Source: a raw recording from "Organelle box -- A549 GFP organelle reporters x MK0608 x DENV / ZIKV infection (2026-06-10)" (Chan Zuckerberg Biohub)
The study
Live A549 human lung adenocarcinoma cells carry one GFP organelle marker and one mCherry virus reporter. They are left uninfected or infected with dengue or Zika virus, with MK-0608, which blocks viral genome replication, or its solvent DMSO.

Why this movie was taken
It is one field of well 09, uninfected with 30 uM MK-0608, a drug-only control; nobody chose it for what it shows. Top left: GFP-TOMM20 (mitochondrial outer membrane), a maximum projection that may not span the whole cell depth. Top right: label-free phase, one plane. Bottom left: mCherry pAL40, a dengue infection sensor; from general knowledge, such sensors sit in the endoplasmic reticulum and move to the nucleus once cut by the viral protease. Bottom right: merge, GFP green, mCherry magenta. Spinning-disk confocal, 0.352 µm per pixel. Four frames, at 0, 6, 12 and 18 h after the first; cells can move, divide or detach unseen between them. Fluorescence is reduced in size, at gamma 0.7, and the brightest parts can saturate. Bleaching, drift and focus are uncorrected.

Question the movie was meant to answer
Without virus but with the drug, what do the mitochondria, the sensor signal and the cells look like over 18 h, and does anything change?

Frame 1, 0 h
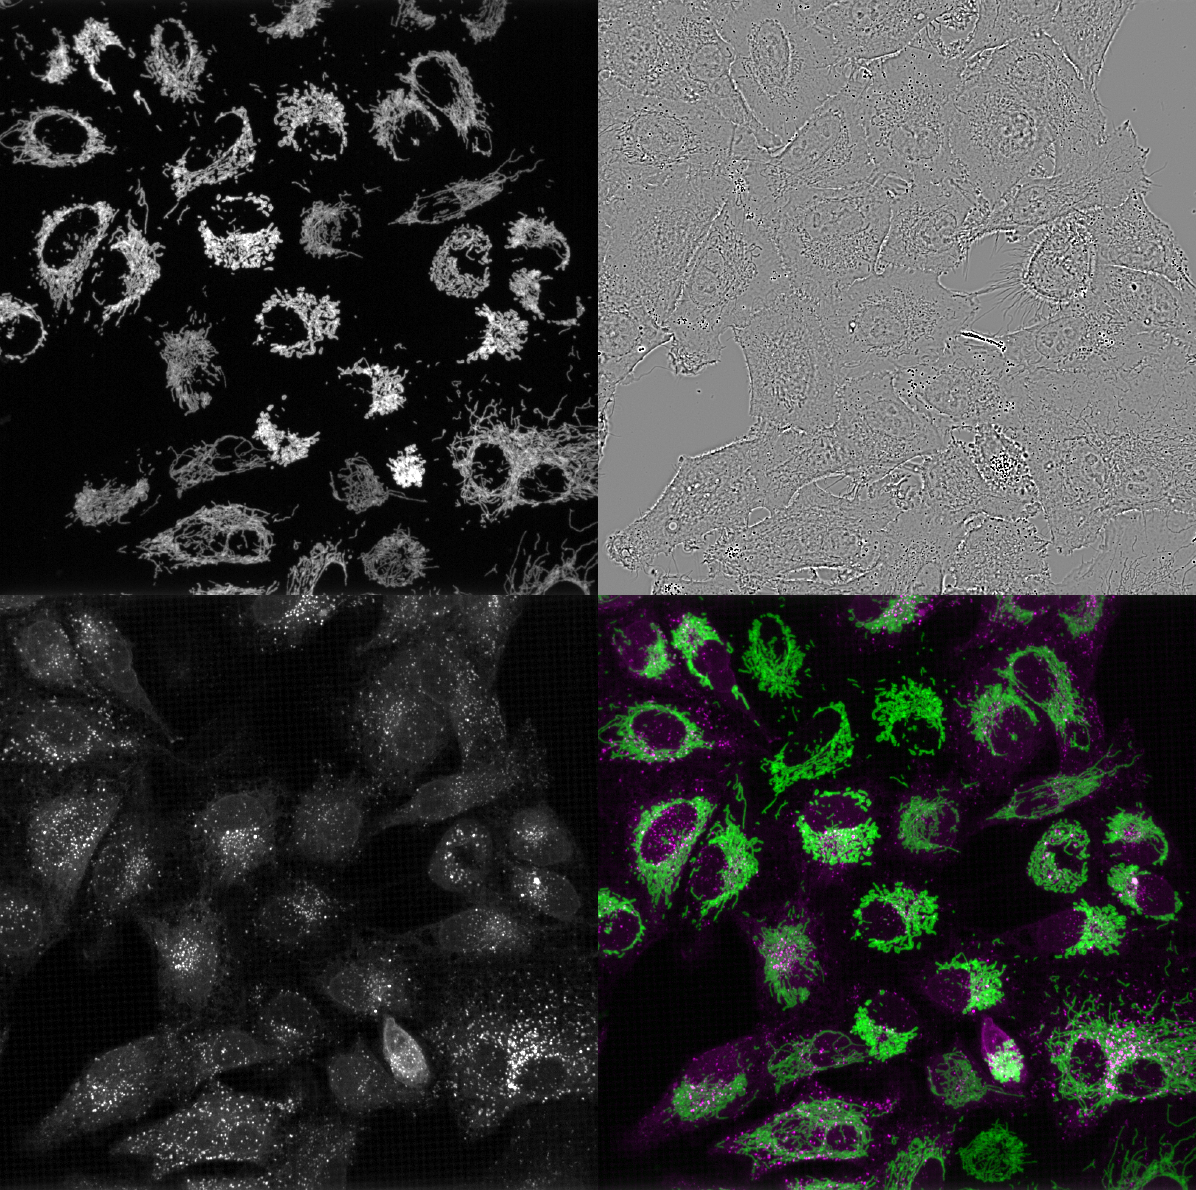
These A549 cells form a nearly continuous spread epithelial layer, with bare gaps over about 7% of the field. One compact cell holds on by retraction fibres. Its centre excludes both mitochondria and sensor in an irregular patch with no nuclear outline, so it is probably in mitosis, with chromosomes filling that space, rather than simply contracted. GFP-TOMM20, part of the import receptor on the outer membrane, outlines mitochondria, whose shape reflects the balance of fusion, fission and transport along microtubules. That balance already differs between neighbours: some carry long, branched tubules reaching outward, others short, thick rods crowded around or to one side of the nucleus, so fragmentation here cannot be attributed to virus. One small, narrow cell, granular in phase, has condensed mitochondria and unusually strong sensor signal; it may be stressed or contracted.

The sensor should stay out of the nucleus unless dengue protease cuts it. Here it forms a weak cell-body haze with many puncta, often near the nucleus, and its level varies widely; some cells show almost none. The puncta are probably lysosomes or aggregates, since mCherry resists lysosomal breakdown. Smooth haze over many nuclei is brighter than thin outer cytoplasm but about equal to the thicker cytoplasm among the mitochondria, which sets a background for judging cleavage.

MK-0608 is an adenosine analogue that stops viral RNA synthesis. Related 2′-C-methyl nucleosides can be used, poorly, by mitochondrial RNA polymerase and then stop its transcripts (PMC3499576), so this control tests for drug effects alone. One frame cannot separate those from normal variation.

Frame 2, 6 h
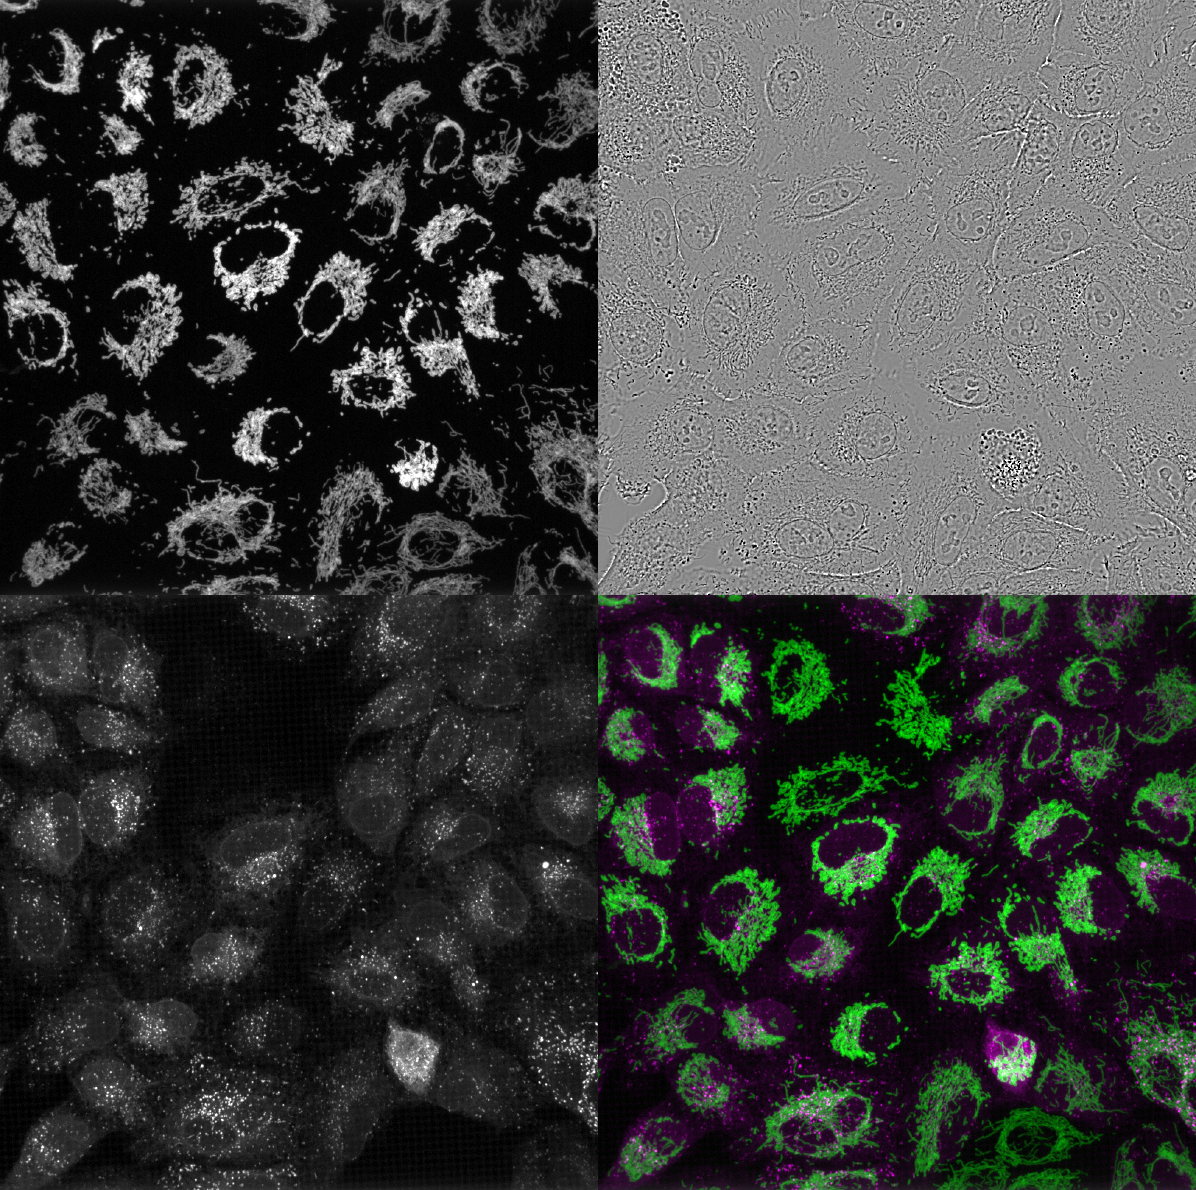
The layer has closed up: cells have spread or migrated into the bare gap on one side and filled most of the other, leaving well under a tenth of the bare area of 0 h. More cells now share the field, packed more closely. The rounded, probably mitotic cell is no longer recognisable, and no new mitotic figure is evident, so divisions between frames could contribute. The drug has therefore not visibly stopped the cells from spreading and covering the substrate.

Mitochondria remain mixed. Many cells hold short, thick rods packed around or beside the nucleus, while several large spread cells keep long tubules. Across the whole field the average thickness of the mitochondria and the share of short pieces are essentially those of 0 h, so neither crowding nor MK-0608 has shifted the population toward fragments. Two touching neighbours now lie nucleus to nucleus, each with its mitochondria and sensor puncta on the outer flank.

The narrow, strongly sensor-positive cell has broadened from about 185 to 275 µm² and is still full of granules or vesicles in phase, its mitochondria still clumped. It is probably stressed, but remains attached.

Sensor puncta persist, and smooth nuclear haze is about as bright as at 0 h, matching or slightly exceeding thin cytoplasm. Without virus, this is background, perhaps nuclear thickness or free mCherry, which can reach nuclei by way of lysosomes in HeLa cells (PMC13399571). Sharper nucleoli probably reflect a different focal plane.

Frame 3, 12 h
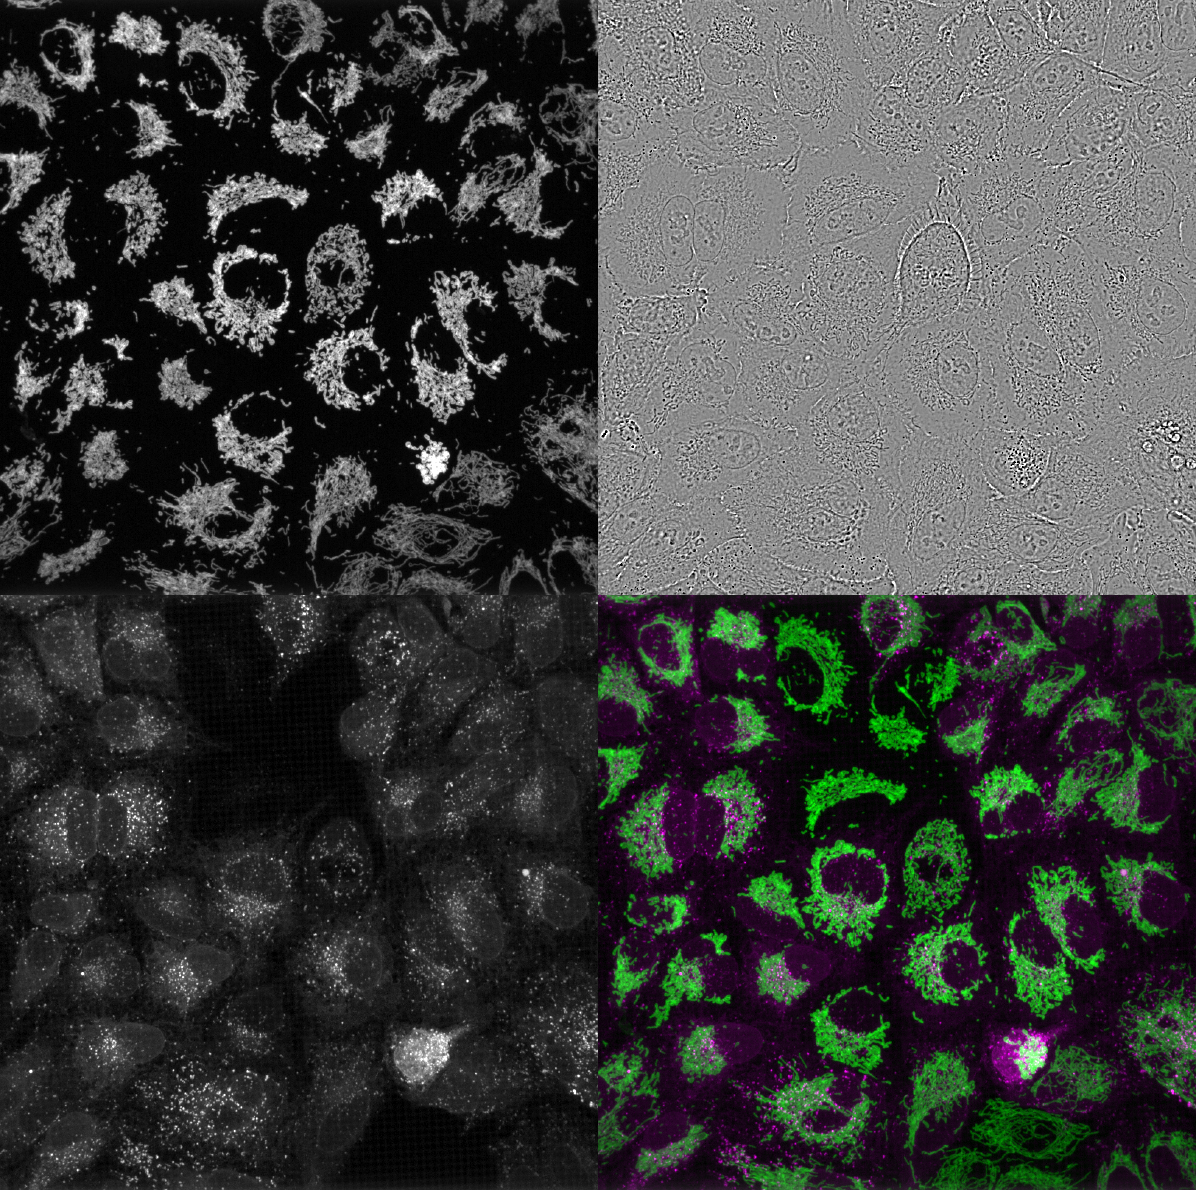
The layer keeps rearranging and dividing under MK-0608 without any shared decline: cells have closed the last obvious bare gap, and their mitochondria have not fragmented as a population. Large spread cells still hold long tubules beside neighbours with short rods or crescents.

One central cell has pulled in its edge, leaving a fringe of retraction fibres, and its short mitochondria are spread almost evenly through the cell body. It has lost its nuclear outline. A bar about 16 µm long across its middle shuts out sensor and nearly all mitochondria, and phase shows dense granular material there. These are probably chromosomes lined up on a metaphase plate, although no DNA label confirms it. A second cell near the upper edge has a similar irregular void ringed by sensor puncta and may also be in mitosis. Nearby, where one sensor-dark cell lay at 6 h, two sensor-dark nuclei now sit side by side, each with its own mitochondrial mass, probably recent daughters.

The stressed cell has worsened. Its mitochondria are now bright, bead-like spheres collapsed to one side, probably swollen or fragmented by failing fusion and transport, yet it remains attached. As it was abnormal from the start, the drug need not be the cause.

Sensor puncta and faint nuclear haze persist at varied levels, with no clear nuclear accumulation, as expected without dengue protease.

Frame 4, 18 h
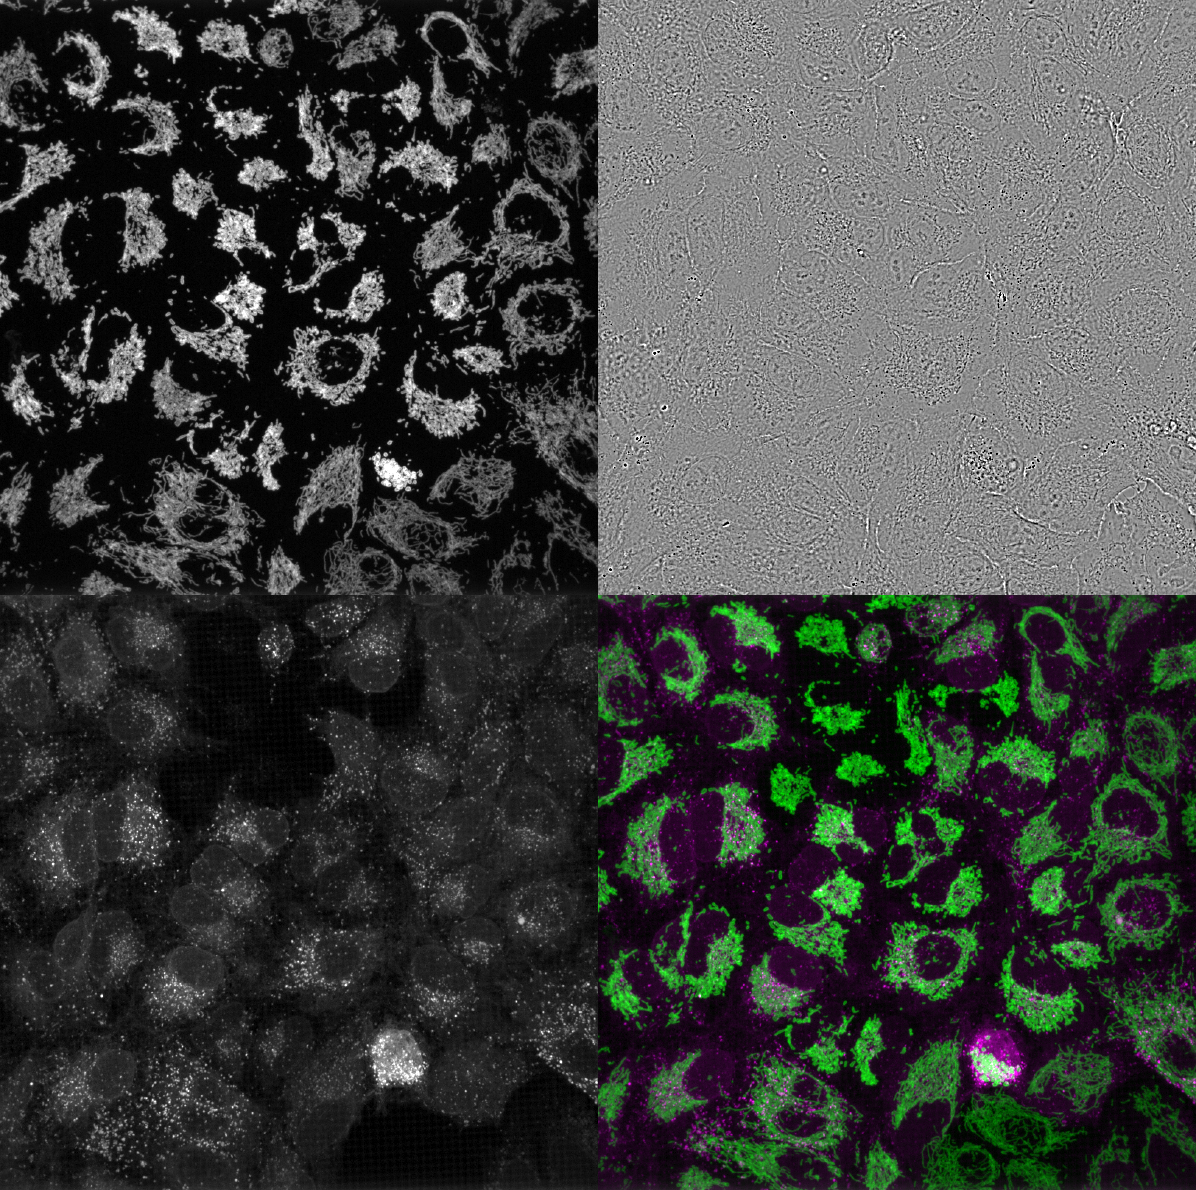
The layer keeps growing denser under MK-0608. Where the probable metaphase cell stood, two smaller cells now lie one on each side of the former plate, as daughters pulled apart by its spindle would, and similar small neighbours crowd beside them. The patch of sensor-dark cells near the upper middle tells the same story: it held three cells at 0 h, about four at 12 h, and now at least six smaller ones, enclosed by sensor-positive neighbours. Together these strongly suggest that the drug does not block proliferation, though separation itself went unseen and migration may add some cells. Near the upper edge, one sensor-positive cell has a rounded outline and a ball of mitochondria only about 13 µm across, far smaller than the metaphase cell; it is more likely a contracted cell or new daughter than one rounding up to divide.

Mitochondria still vary by cell: many crowded cells hold short, clumped rods while large spread cells keep long tubules, and the average thickness across the field has not changed since 0 h. The stressed cell's mitochondria are now separate spheres, some ring-like, consistent with swelling, yet it stays attached after 18 h, larger and brighter in sensor than at first.

Sensor puncta persist but fewer are very bright, as also happens in uninfected DMSO wells, so bleaching or dilution by growth may explain it. Smooth nuclear haze remains weak and similar across cells, the expected uncleaved background. Sensor-dark patches contain cells with normal-looking mitochondria, so those cells simply express little sensor. Subtle drug effects cannot be excluded.

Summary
Mitochondria continually fuse, divide and move along microtubules, so cell shape and packing affect their arrangement. GFP-TOMM20 reports that arrangement, while the sensor should stay outside the nucleus unless dengue protease cuts it. At 0 h these A549 cells had bare gaps over about 7% of the field, one probably mitotic cell, and mixed networks: long tubules in some, short rods in others. By 6 h the layer had spread over most gaps, and by 12 h the last obvious one was closed. At 18 h it was denser, with roughly 40 mitochondrial masses against about 30 at the start, and TOMM20 covering about 35% of the field against 24%. A cell on retraction fibres at 12 h held a bar free of sensor and mitochondria, probably a metaphase plate; at 18 h two smaller cells lay on either side of that place. Large spread cells kept tubules throughout, many crowded cells held compact rods, and the field's average mitochondrial thickness stayed flat. One abnormal cell stayed attached while its mitochondria became separate spheres. Sensor puncta persisted, with weak haze over nuclei.

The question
This movie answers partly. All four frames show an attached layer with mixed mitochondria and no population-wide fragmentation or detachment. What changes, from 0 to 18 h, is density, through spreading and probably division; mitochondrial shape does not shift measurably. Nuclear haze is weak and nearly constant, close to the level of cytoplasm among the mitochondria and often above thin cytoplasm. It could reflect nuclear thickness or free mCherry. In a dengue-infected DMSO field of the same experiment about 30 nuclei light up by 12 h, typically some twenty times above cytoplasm, so this background is easily told from cleavage. Two uninfected DMSO fields show the same mixture of tubules and rods, so MK-0608 has no gross effect here, but two denser fields from one well cannot exclude a subtle one. TOMM20 does not report respiration or mitochondrial transcription. Six-hour gaps hide most divisions and any deaths.

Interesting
1. One cell pairs very strong sensor signal with clumped, then spherical mitochondria, yet survives 18 h while its sensor footprint grows from about 185 to 310 µm² and its signal brightens by about a quarter. Sensor overload might stress the endoplasmic reticulum and mitochondria, or a sick cell might concentrate protein. The association is clear but rests on one cell; the cause is unknown. Test across many cells with sensor dose, membrane-potential dye and ER-stress markers.

2. Left of centre, two nuclei lie side by side with mitochondria and sensor puncta on their outer flanks from 6 to 18 h. They may be sister cells with mirrored polarity, or one binucleate cell; separate sensor outlines and a border between the nuclei at 6 h favour two cells. The arrangement is clear, its origin uncertain. Membrane and centrosome labels with imaging every few minutes would tell.

3. Near the upper middle, neighbouring cells with normal-looking mitochondria show almost no sensor at every time, and their number rises from three to at least six. They may be a dividing clone that silenced or never carried it, and would be scored uninfected even if infected. I am fairly sure of the low signal and the increase, less of clonality. Test with lineage tracking, sorting and viral-antigen staining in infected wells.

